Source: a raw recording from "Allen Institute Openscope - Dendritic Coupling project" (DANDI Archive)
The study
The authors image two depths of mouse visual cortex at once, one aimed at distal apical dendrites and one at cell bodies below, while mice habituated to visual patterns see them kept or violated. The collection was made to test predictive coding proposals.

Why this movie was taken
It is one excerpt of many recordings, not chosen for what it shows, and may be uneventful. Awake head-fixed female mouse 655580 (Rbp4-Cre;Camk2a-tTA;Ai93, 114 days old), anteromedial visual area; two-photon GCaMP6f in layer 5 pyramidal neurons (brighter when calcium rises). Left: nominal depth 12 µm, aimed at apical dendrites. Right: 345 µm, aimed at cell bodies. A bright cell can ghost at the same spot in the other panel. Clip 0 to 50.12 s, 160 frames, about 0.32 s apart, each averaging 3 raw frames (9.5 Hz), so fast events are blurred. Gabor sequences throughout ('fixed' block: four 0.3 s images, then 0.3 s blank, every 1.5 s); pattern-violating sequences 7.9 to 13.6 s and 28.9 to 34.6 s. Recorded running speed 0 throughout. Motion-corrected and denoised by the authors; fixed contrast set separately per panel, gamma 0.7; possibly rotated or mirrored. Scale not recorded.

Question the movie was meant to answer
Does activity in apical dendrites and cell bodies, and the coupling between them, differ between regular and pattern-violating sequences?

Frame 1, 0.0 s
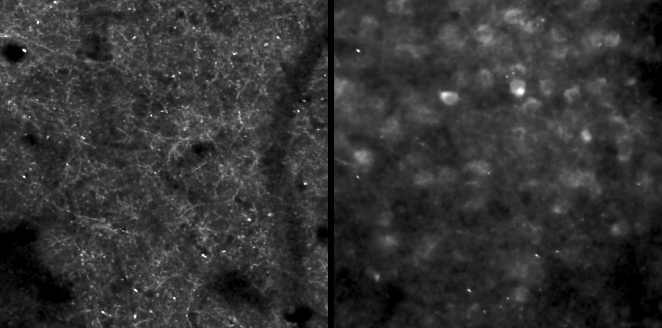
These are layer 5 pyramidal neurons, output cells of visual cortex, seen at both ends. Each has a soma and basal dendrites deep in the cortex and an apical trunk that climbs to a branched tuft just under the pia. From other work, basal inputs carry much of the feedforward drive while tufts receive feedback from higher areas. Back-propagating action potentials and dendritic calcium spikes link the two compartments. Predictive coding proposals suggest that a broken pattern should change tuft activity, somatic activity or their coupling, which GCaMP6f reports as calcium.

In the superficial plane, fine processes interlace into a dense felt, interrupted by dark gaps and a long band that are probably blood vessels. In the deep plane, many somata are dim rings, because GCaMP6f is largely excluded from the nucleus, as expected of healthy, weakly active cells. A few are much brighter, including one with an intense off-centre spot. They may be firing, express more indicator, or overlap another bright structure; one frame cannot separate these. Many sharp deep puncta sit exactly where the superficial plane has puncta, so they are probably ghosts of superficial structures and not deep dendrites. The mouse is stationary and the regular sequence is running, so this is a baseline. No tuft branch can be traced to a particular soma.

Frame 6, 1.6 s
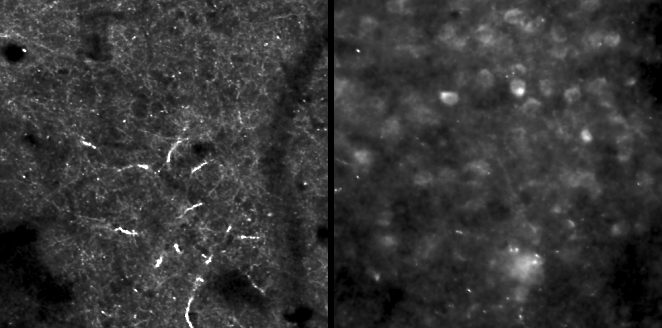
One layer 5 neuron has probably fired a burst that engaged its tuft. From about 1.3 s, scattered superficial branches brighten together, strongly by 1.6 s. Such synchrony across separated segments fits calcium entry through one cell's tuft, by back-propagating spikes, a dendritic calcium spike or both, better than unrelated local synaptic inputs. Several co-active cells remain possible.

Below these branches, a diffuse patch in the deep plane rises faintly by 0.9 s and clearly by 1.6 s, probably the parent soma slightly out of focus. The sharp spots and streaks in and around it match superficial branches in position, so they are probably ghosts; the broad glow has no such counterpart. Its apparent lead is too slight, at this sampling, to say where the event began.

Tuft branches near the round vessel brightened at 0.9 to 1.3 s, then faded, and one deep soma brightened briefly at 0.6 s. No pattern has been violated, so strong tuft activity does not require a violation.

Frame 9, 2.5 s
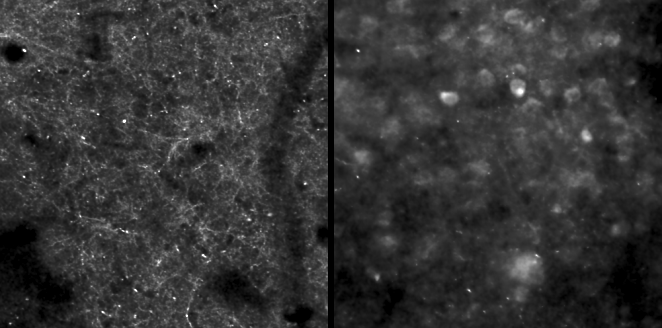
The layer 5 neuron's tuft is clearing its calcium, so the burst has probably ended there. The scattered branches dim slightly by 1.9 s, have lost most of their signal by 2.2 s and are near background at 2.5 s. Their shared decline, like their shared rise, favours one cell's tuft. Pumps and exchangers clear thin dendrites quickly, because membrane area is large relative to volume; GCaMP6f's own off-rate also shapes this decay.

The diffuse deep glow fades less and is still obvious at 2.5 s. If it is the parent soma, its larger volume may clear more slowly, or the cell may still be firing without strongly engaging the tuft. The sharp spots over it fade with the branches, and the one that remains matches a persistent superficial spot, supporting the ghost reading.

The brightest somata elsewhere barely change, which suggests high baseline fluorescence rather than discrete bursts.

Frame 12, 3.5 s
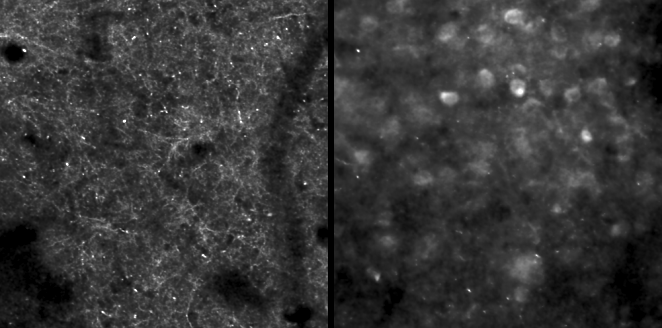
A different, loosely grouped set of layer 5 neurons is becoming active as the earlier burst winds down. Several deep somata in the upper half of the plane brighten between 2.8 and 3.5 s, a compact bright soma lower down steps up by 3.2 s, and a diffuse patch near the middle of the plane rises only at 3.5 s. Their staggered rises suggest modest spiking in separate cells, perhaps driven by the regular images or by shared network input; one cycle cannot show stimulus locking.

In the superficial plane, a long thin dendrite near the top edge and a short row of puncta beside the long vessel brighten by 3.2 to 3.5 s. These local signals could be dendritic activity of the same cells or of others whose somata lie outside the plane; timing alone cannot pair them.

The diffuse glow, the probable parent soma, dims steadily without a second rise. That favours slow calcium clearance over sustained strong firing, while its tuft branches stay quiet.

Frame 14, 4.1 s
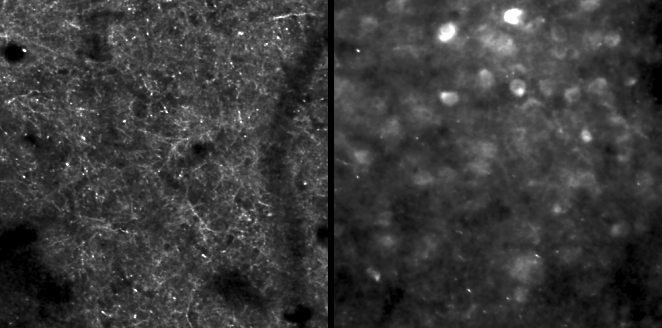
Two layer 5 neurons near the top of the deep plane have probably fired strong bursts in succession. One soma, already modestly active, jumps in brightness by 3.8 s; its neighbour follows by 4.1 s while the first stays bright. Such steep rises point to several closely spaced spikes in each cell. The second still shows a dimmer centre, consistent with the calcium signal being mainly cytoplasmic. A diffuse patch just below them, probably an out-of-focus soma, also rises by 3.8 s and strengthens to 4.1 s, whereas the round soma farther down peaks at 3.8 s and falls back, suggesting weaker firing.

In the superficial plane, the long dendrite at the top edge and branches below the small dark vessel brighten together at 3.8 s, when the first soma jumps and the diffuse patch begins to rise. By 4.1 s the top-edge dendrite is already fading, while processes below the round vessel and others on that side brighten alongside the second soma. The timing permits soma–tuft coupling, but single coincidences cannot establish parentage. The sequence is still regular, so violation is not needed for these bursts.

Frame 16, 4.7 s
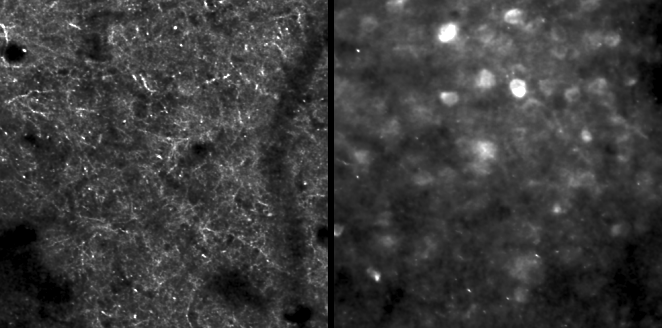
Spiking is passing to another set of layer 5 neurons, without the population firing as one. The soma with the off-centre spot, almost steady until now, brightens abruptly across its whole cytoplasm by 4.7 s, most simply a burst. Its spot was therefore not a sign of constant firing; a granule or overlapping process remains possible. Its neighbour rises more modestly, a diffuse central patch, probably an out-of-focus soma, brightens by 4.4 s and holds, and two cells at the edge and lower corner of the plane begin to load with calcium.

Of the two earlier bursters, the first is clearing its calcium; the second brightens further at 4.4 s and stays bright, so it probably kept firing, although slow indicator decay contributes.

In the superficial plane, the top-edge dendrite fades after 4.1 s as tuft calcium spreads to many other branches. Those below and around the round vessel reach their peak at 4.4 to 4.7 s, in step with the diffuse central patch and the second burster, while a process near the small dark vessel and a row of segments light up by 4.7 s. Tuft activity is thus also changing hands, but overlapping events prevent pairing with somata.

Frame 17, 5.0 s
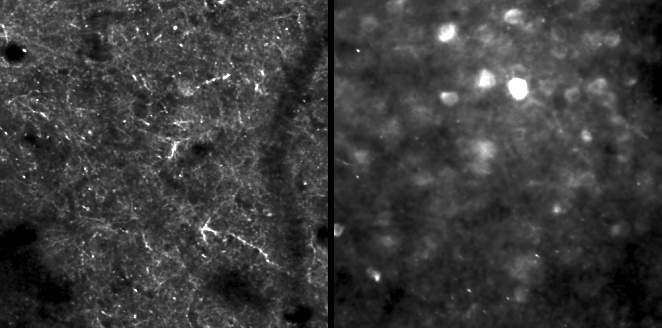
The soma with the off-centre spot is still gaining calcium, so its burst probably continued past 4.7 s. Its whole profile now saturates the display, which hides the dimmer nucleus. Its neighbour also climbs further, as does a cell at the edge of the deep plane, while the diffuse central patch dims slightly and the second earlier burster begins to clear, its darker centre returning.

Tuft dendrites become strongly active alongside this. A forked dendrite and its long daughter branch, faint at 4.7 s, light up along their length by 5.0 s; the process near the small dark vessel and the row of segments brighten further. Calcium entry along a connected branch and in separate segments suggests back-propagating or dendritic spikes rather than isolated synaptic inputs. The bursting soma is a plausible parent, but its neighbour, the edge and lower-corner cells and unseen cells remain candidates. A faint round glow beside the segment row matches that soma's position, so it is probably a ghost. Regular images are still playing, so this is strong baseline co-activity.

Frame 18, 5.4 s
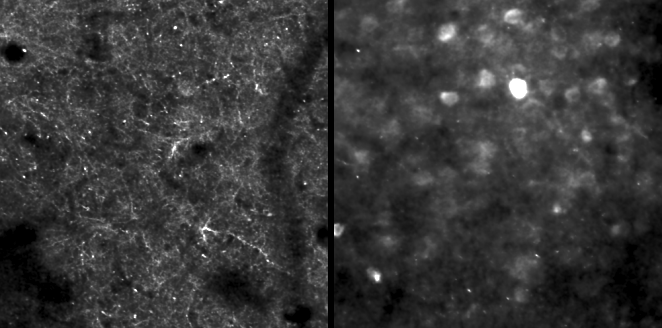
Several active layer 5 neurons are now clearing calcium, but the soma with the off-centre spot stays loaded and two cells at the rim of the deep plane reach their peak. That spotted soma still saturates the display, so continued firing and slow clearance from a high peak cannot be told apart. Its neighbour, the diffuse central patch and the second earlier burster all dim by 5.4 s, suggesting their firing has slackened or stopped. A soma at the edge and a small cell at the lower corner climb further between 5.0 and 5.4 s, so they are probably still firing.

The tuft signals are falling, but unevenly. The row of segments loses most of its brightness and the process near the small dark vessel dims clearly, whereas the forked dendrite and its daughter fade only partly. Different parent cells could explain this, as could later or larger calcium entry in the forked dendrite. Its persistence alongside the saturated soma is compatible with their belonging to one cell, but does not show it, because that soma's time course is hidden and the two rim cells are active too. The sequence is still regular.

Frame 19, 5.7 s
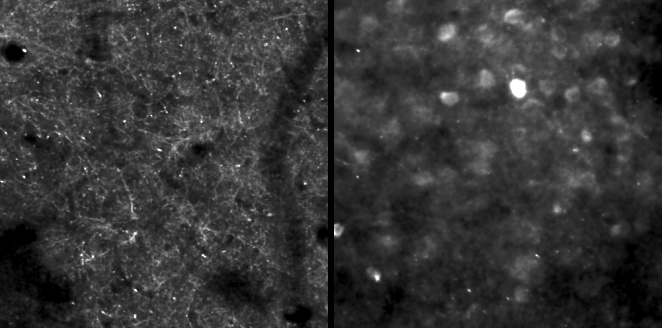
The forked tuft dendrite has now cleared most of its calcium, while the soma with the off-centre spot remains heavily loaded. The fork and its long daughter branch fall to near background by 5.7 s, and the process near the small dark vessel also fades. The soma's saturated profile shrinks by about a quarter, suggesting that its calcium is beginning to fall from a high peak. If they belong to one cell, thin dendrites clearing faster than a soma would explain the mismatch; so would continued somatic spiking that engages the tuft weakly. The fork's earlier persistence is therefore no real evidence for pairing them.

A different set of tuft dendrites is switching on: a short branch and clumped twigs between the fork and the large dark gaps brighten together by 5.7 s, probably another cell's tuft event. No deep soma starts a strong rise with them, but the edge soma is still near its peak and the lower-corner cell has only begun to dim, so either could be the parent; a cell outside this plane could be too. The regular sequence continues.

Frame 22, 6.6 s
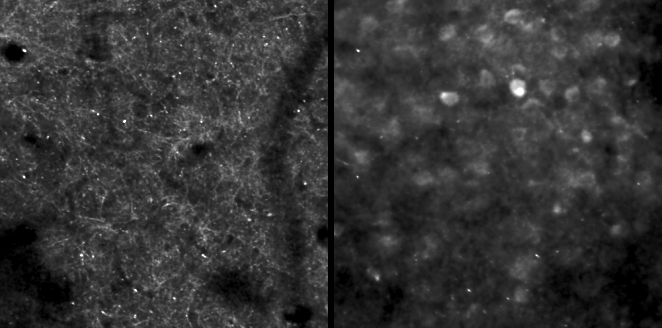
The layer 5 neuron with the off-centre spot has probably stopped bursting and is clearing its somatic calcium. Its cytoplasm drops out of saturation from 6.0 to 6.3 s and dims further by 6.6 s, while the spot stays saturated. That smooth fall without a second rise argues against continued strong firing. The second earlier burster, the diffuse central patch and the neighbour of the spotted soma also keep fading; the neighbour is close to its resting level by 6.6 s.

Tuft events continue, but briefly. The branch and clumped twigs active at 5.7 s are largely cleared by 6.0 to 6.3 s. The somata at the edge and lower corner of the deep plane dim over the same period, which keeps them possible parents. A pair of curved branches then brightens from 6.0 s, peaks at 6.3 s and nearly vanishes by 6.6 s. No deep soma rises strongly with it, so its parent may be out of view, or the calcium entry may be local. The regular sequence continues.

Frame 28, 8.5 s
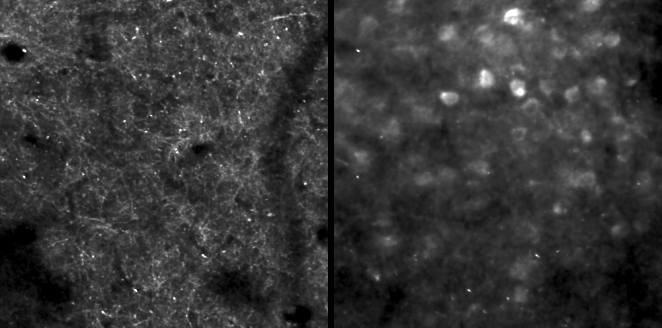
Layer 5 activity revives after a lull, with two neurons probably firing bursts. Between 6.6 and 7.9 s no strong new somatic event appears, and the soma with the off-centre spot keeps clearing calcium while its spot stays intense, favouring a granule or overlapping structure. A soma at the top of the deep plane, probably one of the earlier bursters there, brightens modestly at 8.2 s and strongly by 8.5 s, when a cell beside the spotted soma jumps abruptly.

Tuft calcium rises at 8.5 s in the long top-edge dendrite and scattered short segments. That dendrite also accompanied top-plane somatic bursts at 3.8 s, so the repeat strengthens coupling as a possibility without proving parentage. Back-propagation takes milliseconds, so the one-frame lag more likely means that only stronger firing loaded the tuft detectably.

The violating sequence began at 7.9 s, but similar events occurred during regular ones, and its unexpected image may not yet have appeared.

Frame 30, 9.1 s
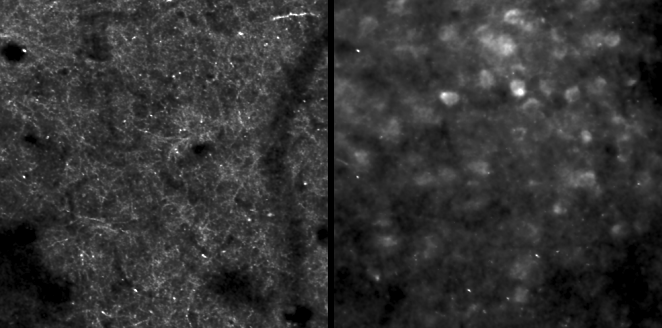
A layer 5 neuron below the two top-plane bursters has probably fired, while those active at 8.5 s have stopped. The top soma dims sharply by 8.8 s and the cell beside the spotted soma falls steadily to a faint profile by 9.1 s, so neither is sustaining strong firing. The diffuse patch below the top soma, probably an out-of-focus cell body, brightens by 8.8 s and holds.

The long top-edge dendrite gains calcium by 8.8 s and stays bright at 9.1 s, while other superficial segments fade. A thin dendrite should not outlast its soma's decline if both reflect one burst, so my suggested pairing with the top soma weakens. The diffuse patch, which also rose with this dendrite at 3.8 s, is a better candidate, though unseen cells remain possible.

All four images of the first violating sequence should now have played, but this resembles the regular-sequence event at 3.8 s, so no violation effect can be inferred.

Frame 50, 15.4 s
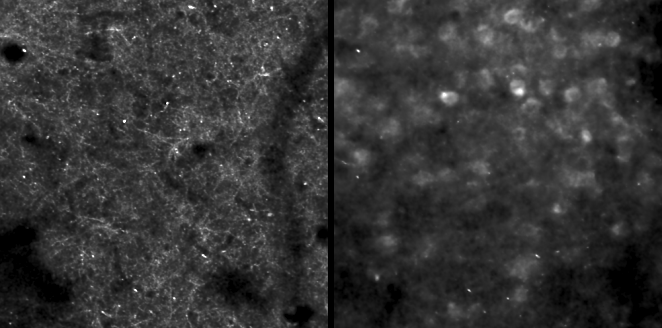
Layer 5 activity stays sparse through the rest of the violating sequences, then tuft signals return once regular ones resume. The top-edge dendrite and the diffuse patch below the top soma have both lost their calcium by 10.1 s, which keeps them compatible with one cell. The top soma is strongly bright at 12.3 s, probably after a burst, but that dendrite stays dark, further weakening their suggested pairing, unless coupling varies between bursts. The diffuse patch low in the deep plane, which glowed under the tuft event at 1.6 s, rises again at 11.7 to 12.0 s to roughly 40% of its earlier amplitude and then fades slowly. The tuft branches that accompanied it before stay dark. If they are its tuft, a weaker somatic burst has failed to load them, as attenuating back-propagating spikes would predict. A soma at the plane's edge jumps at 14.5 s and has mostly cleared by 15.4 s.

Tufts are largely quiet from 9.4 to 15.1 s, with only small, brief events around 12.3 s. At 15.4 s, scattered branches and puncta light up alongside a modest rise in one soma near the lower edge of the deep plane, so that cell or parents out of view could be responsible. Violation produced no tuft surge here, but one block cannot test the prediction.

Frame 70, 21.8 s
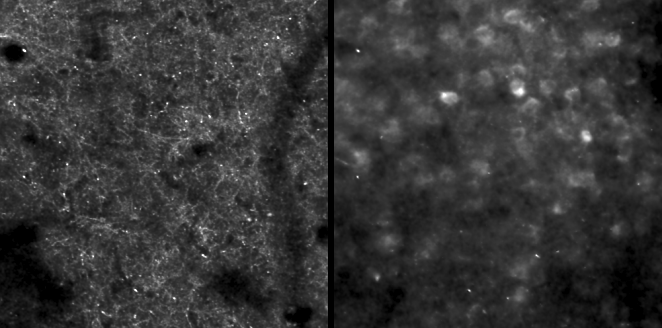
Layer 5 cells fire one after another during these regular sequences, and one of them probably with a tuft event. At 16.7 s a two-armed tuft branch beside the large dark gap lights up along its length, stays bright at 17.0 s and is nearly clear by 17.3 s. One soma to the side of the spotted cell jumps in the same frame and falls with it, the only strong somatic rise then, so it is a good candidate parent, though one coincidence proves nothing.

Other bursts are brief. A soma low in the plane peaks at 15.8 s, a diffuse patch beside the compact bright soma at 17.6 s, a soma in the middle of the plane at 18.0 s and the top soma at 18.9 s. The compact soma climbs from 15.4 s, peaks sharply at 17.3 s and stays well above its earlier level through 21.8 s. GCaMP6f usually decays within about a second after modest firing, so repeated spiking is likelier than slow clearance of one burst, although a small focal shift could contribute.

Short processes near the small dark vessel brighten weakly at 17.3 to 17.6 s, and a cluster of twigs and puncta lights briefly at 21.7 s, just after a soma in the upper part of the plane peaks at 21.4 s. The compact soma's prolonged signal has no equally sustained tuft counterpart in view.

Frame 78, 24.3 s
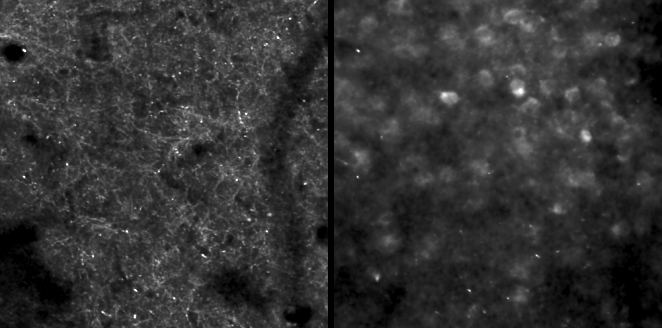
One layer 5 neuron has probably fired two bursts about a second apart. A diffuse patch just below a small ring-shaped soma in the middle of the deep plane, probably an out-of-focus cell body, jumps between 22.1 and 22.7 s, sags by 23.0 s and rises almost as high again at 23.6 s. Clearance of a single burst would not turn upward, so the cell resumed firing. It then fades but is still above its resting level at 24.3 s.

In the superficial plane, the clustered twigs lit at 21.7 s are already quiet by 22.4 s. A slanting tuft branch near the large dark gap lights up at 23.3 to 23.6 s, with the second somatic rise, and is gone by 23.9 s. It was dark during the first rise, so if it belongs to this cell, only the second burst engaged it; another parent is equally possible. A short row of segments near the long vessel brightens gradually from 21.4 s, peaks near 23.3 s and declines slowly, unlike the patch, which suggests continuing dendritic events or a different cell.

The compact soma dims only slightly, so high baseline fluorescence now competes with my repeated-spiking reading. Patterns are still regular.

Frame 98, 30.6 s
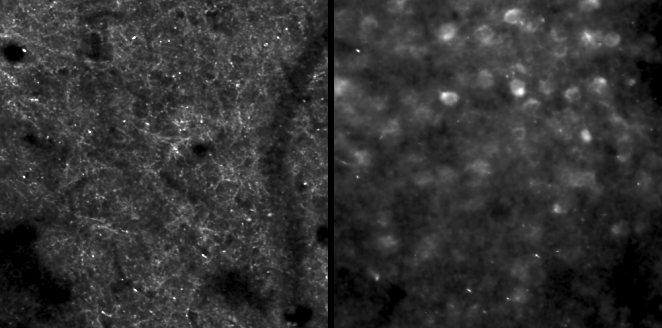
One layer 5 neuron has probably had a strong dendritic calcium event. A long tuft branch, dark at 26.8 s, lights up along its bent course toward the long vessel at 27.1 s, is brightest at 27.4 s and has gone by 27.7 s. Calcium along so much connected membrane favours a dendritic spike or back-propagating burst over isolated synaptic inputs. A soma beside the spotted cell climbs from 26.5 s, peaks at 27.4 s and then dims, a candidate parent though a modest one. The top soma peaks earlier, at 26.8 s.

Two other cells then burst while images are still regular: a soma near the lower edge at 28.4 s and, much more strongly, one at the plane's edge at 28.7 s. Neither brings an obvious tuft event.

During the first violating sequence, which begins at 28.9 s, a group of upper somata rises. The top soma jumps at 29.6 s, about when the fourth image should appear, and four others peak at 30.2 to 30.6 s, with many scattered twigs, including some near the small vessel, at 30.2 s. These cells also became active together around 3.5 s under regular images, and the top soma's rise may precede any unexpected image, so a violation response remains only a possibility.

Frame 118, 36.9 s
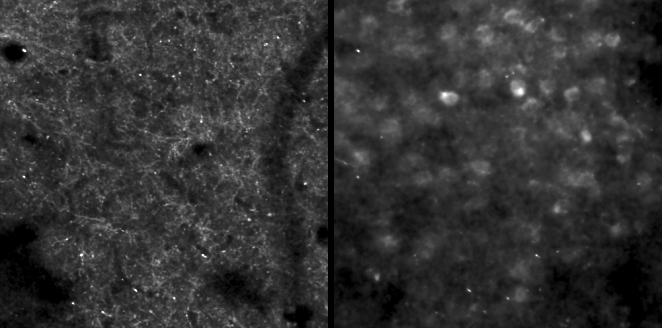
Part of the upper group of layer 5 neurons fires again, then activity falls away. The somata bright at 30.6 s have mostly cleared by 31.5 s, along with their accompanying twigs. At 32.1 s, early in the third violating sequence, the top soma and its neighbour both brighten strongly, the neighbour more than at 30.6 s, and one more cell of the group follows weakly at 33.4 s. Two others scarcely respond. A partial repeat 1.5 to 2.5 s later, without another after 33.4 s, neither establishes nor excludes a violation response: it could reflect recurring network drive or adaptation.

Tufts do not join this second round; the superficial plane is at its quietest from 30.9 to 35.3 s. A few puncta near a large dark gap brighten from 34.3 s and persist to 36.9 s, too steadily for a single burst. Separate segments and puncta, some beside the long vessel, light briefly at 35.6 to 35.9 s. No matching somatic rise is visible, so local calcium entry or parents outside the plane remain possible.

The spotted soma stays nearly constant and its bright neighbour drifts up modestly to 36.5 s, while the compact soma slowly loses calcium, so that cell's long elevation is not simply a fixed baseline.

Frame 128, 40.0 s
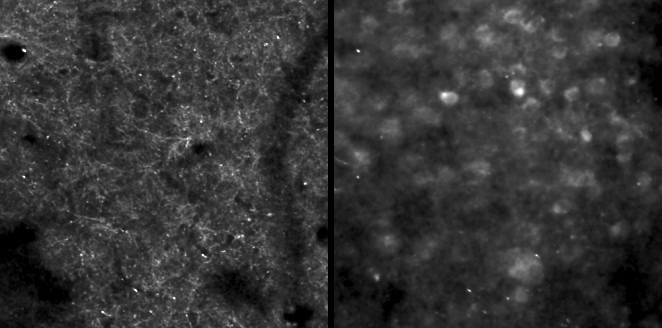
Layer 5 activity stays low for about 2.5 s, then one neuron probably fires a burst, with regular images long since resumed. The diffuse patch low in the deep plane holds faint through 39.4 s and is clearly brighter and wider by 40.0 s, although its rise is only about a fifth of the one at 1.9 s. Its spread beyond a normal soma outline suggests an out-of-focus cell body, perhaps with proximal dendrites; overlapping cells or local neuropil are also possible. The sharp spot at its edge was already there and matches a superficial spot, so it is probably a ghost.

In the tufts, the curved processes beside the small vessel, quiet since 36 s, brighten at 39.7 to 40.0 s, and a short row of puncta above the large dark gap near the long vessel lights up. Most branches that accompanied this patch at 1.6 s stay dark. If the pairing holds, a weak burst reaches only a little of the tuft, which would fit other work in primary visual cortex, where about 40% of somatic events fade before the tuft (PMC6974354). The vessel-side processes have also brightened alongside other deep cells, so they probably belong to several neurons. The compact and spotted somata scarcely change.

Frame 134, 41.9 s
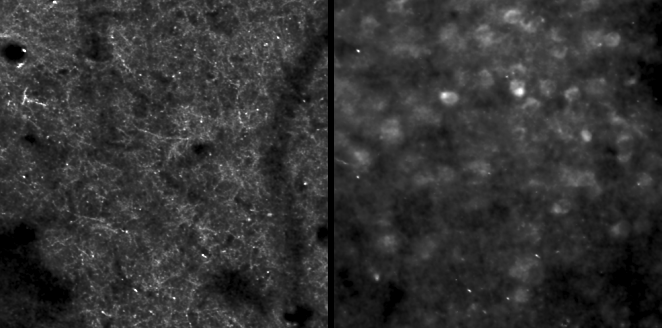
One layer 5 neuron has probably just had a strong tuft event, while the low deep cell clears calcium from its burst. Its diffuse patch dims most between 40.0 and 41.0 s, then settles to a faint, almost steady glow, as expected when firing stops and the indicator releases calcium. The short row of puncta above the large dark gap fades over about the same time, whereas the curved vessel-side processes are dark again by 40.3 s. Two small groups of puncta on either side of that gap brighten together at 41.0 s without a matching deep soma. At 41.3 s the second of the early top bursters and a cell at the top edge of the plane brighten modestly, then fall back.

At 41.9 s, a forked branch below the round vessel, barely visible at 41.6 s, lights up sharply along both arms. A short segment at the vessel's rim and a twig farther away brighten too, suggesting spike-driven calcium entry into one tuft, though separate cells could coincide. A diffuse deep patch on the same side brightens modestly and is a possible parent, perhaps out of focus. Regular images are still playing, so this again needs no violation.

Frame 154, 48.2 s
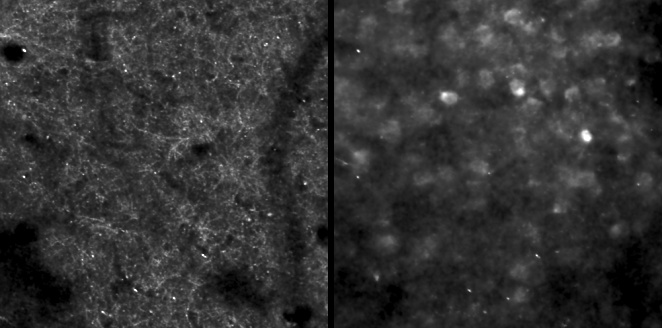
A widespread tuft event occurs without a visible soma, and later the compact layer 5 neuron probably fires repeatedly and builds up calcium. At 44.4 s a long process leading to the small vessel and several separated branches light up together; they persist at 44.7 s and have mostly cleared by 45.0 s. No deep soma rises strongly in those frames. Because tuft events elsewhere are nearly always seen in the parent soma too (PMC6974354), a parent outside this plane is likelier than a purely dendritic event. A soma beside the spotted cell flares only afterwards, at 45.0 s.

The compact soma dips at 45.0 s, then climbs in steps at 46.0, 46.9 and 47.6 s, peaking at 47.6 to 47.9 s. The spotted soma and its bright neighbour hold steady, which argues against a focal shift. Steps over 2 to 3 s suggest repeated bursts. The largest step coincides with branches near the round vessel and beside the long vessel that flash at 47.6 s, but the earlier steps lack them, and the top soma, brightest at 47.2 s, is a rival parent for the segments by the long vessel.

The forked branch below the round vessel and its possible deep parent both lose most of their calcium by 42.5 s, which keeps that pairing open.

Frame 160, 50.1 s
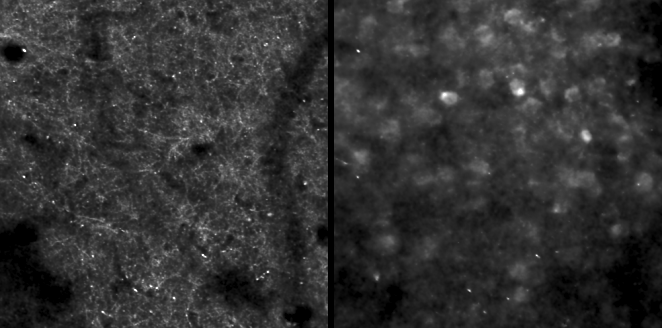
The compact layer 5 neuron has probably slowed or stopped firing, because its soma loses near-saturation after 48.5 s and dims smoothly through 50.1 s. The decline is slower than GCaMP6f's usual decay after modest firing, so a large calcium load or a few residual spikes probably prolongs it. The spotted soma and its bright neighbour stay steady, again arguing against a focal shift.

Another neuron, a round soma near the edge of the deep plane, rises abruptly at 49.8 s and holds at 50.1 s, most simply after a short burst. At 50.1 s, a beaded row at the rim of the large dark gap and a cluster between the gaps brighten sharply. These same two groups lit together at 41.0 and 43.5 s, so they probably belong to one tuft or share an input. The edge soma was silent at both of those times, which weakens it as their parent despite its present burst; an unseen cell is likelier. Images are still regular, so no violation is needed.

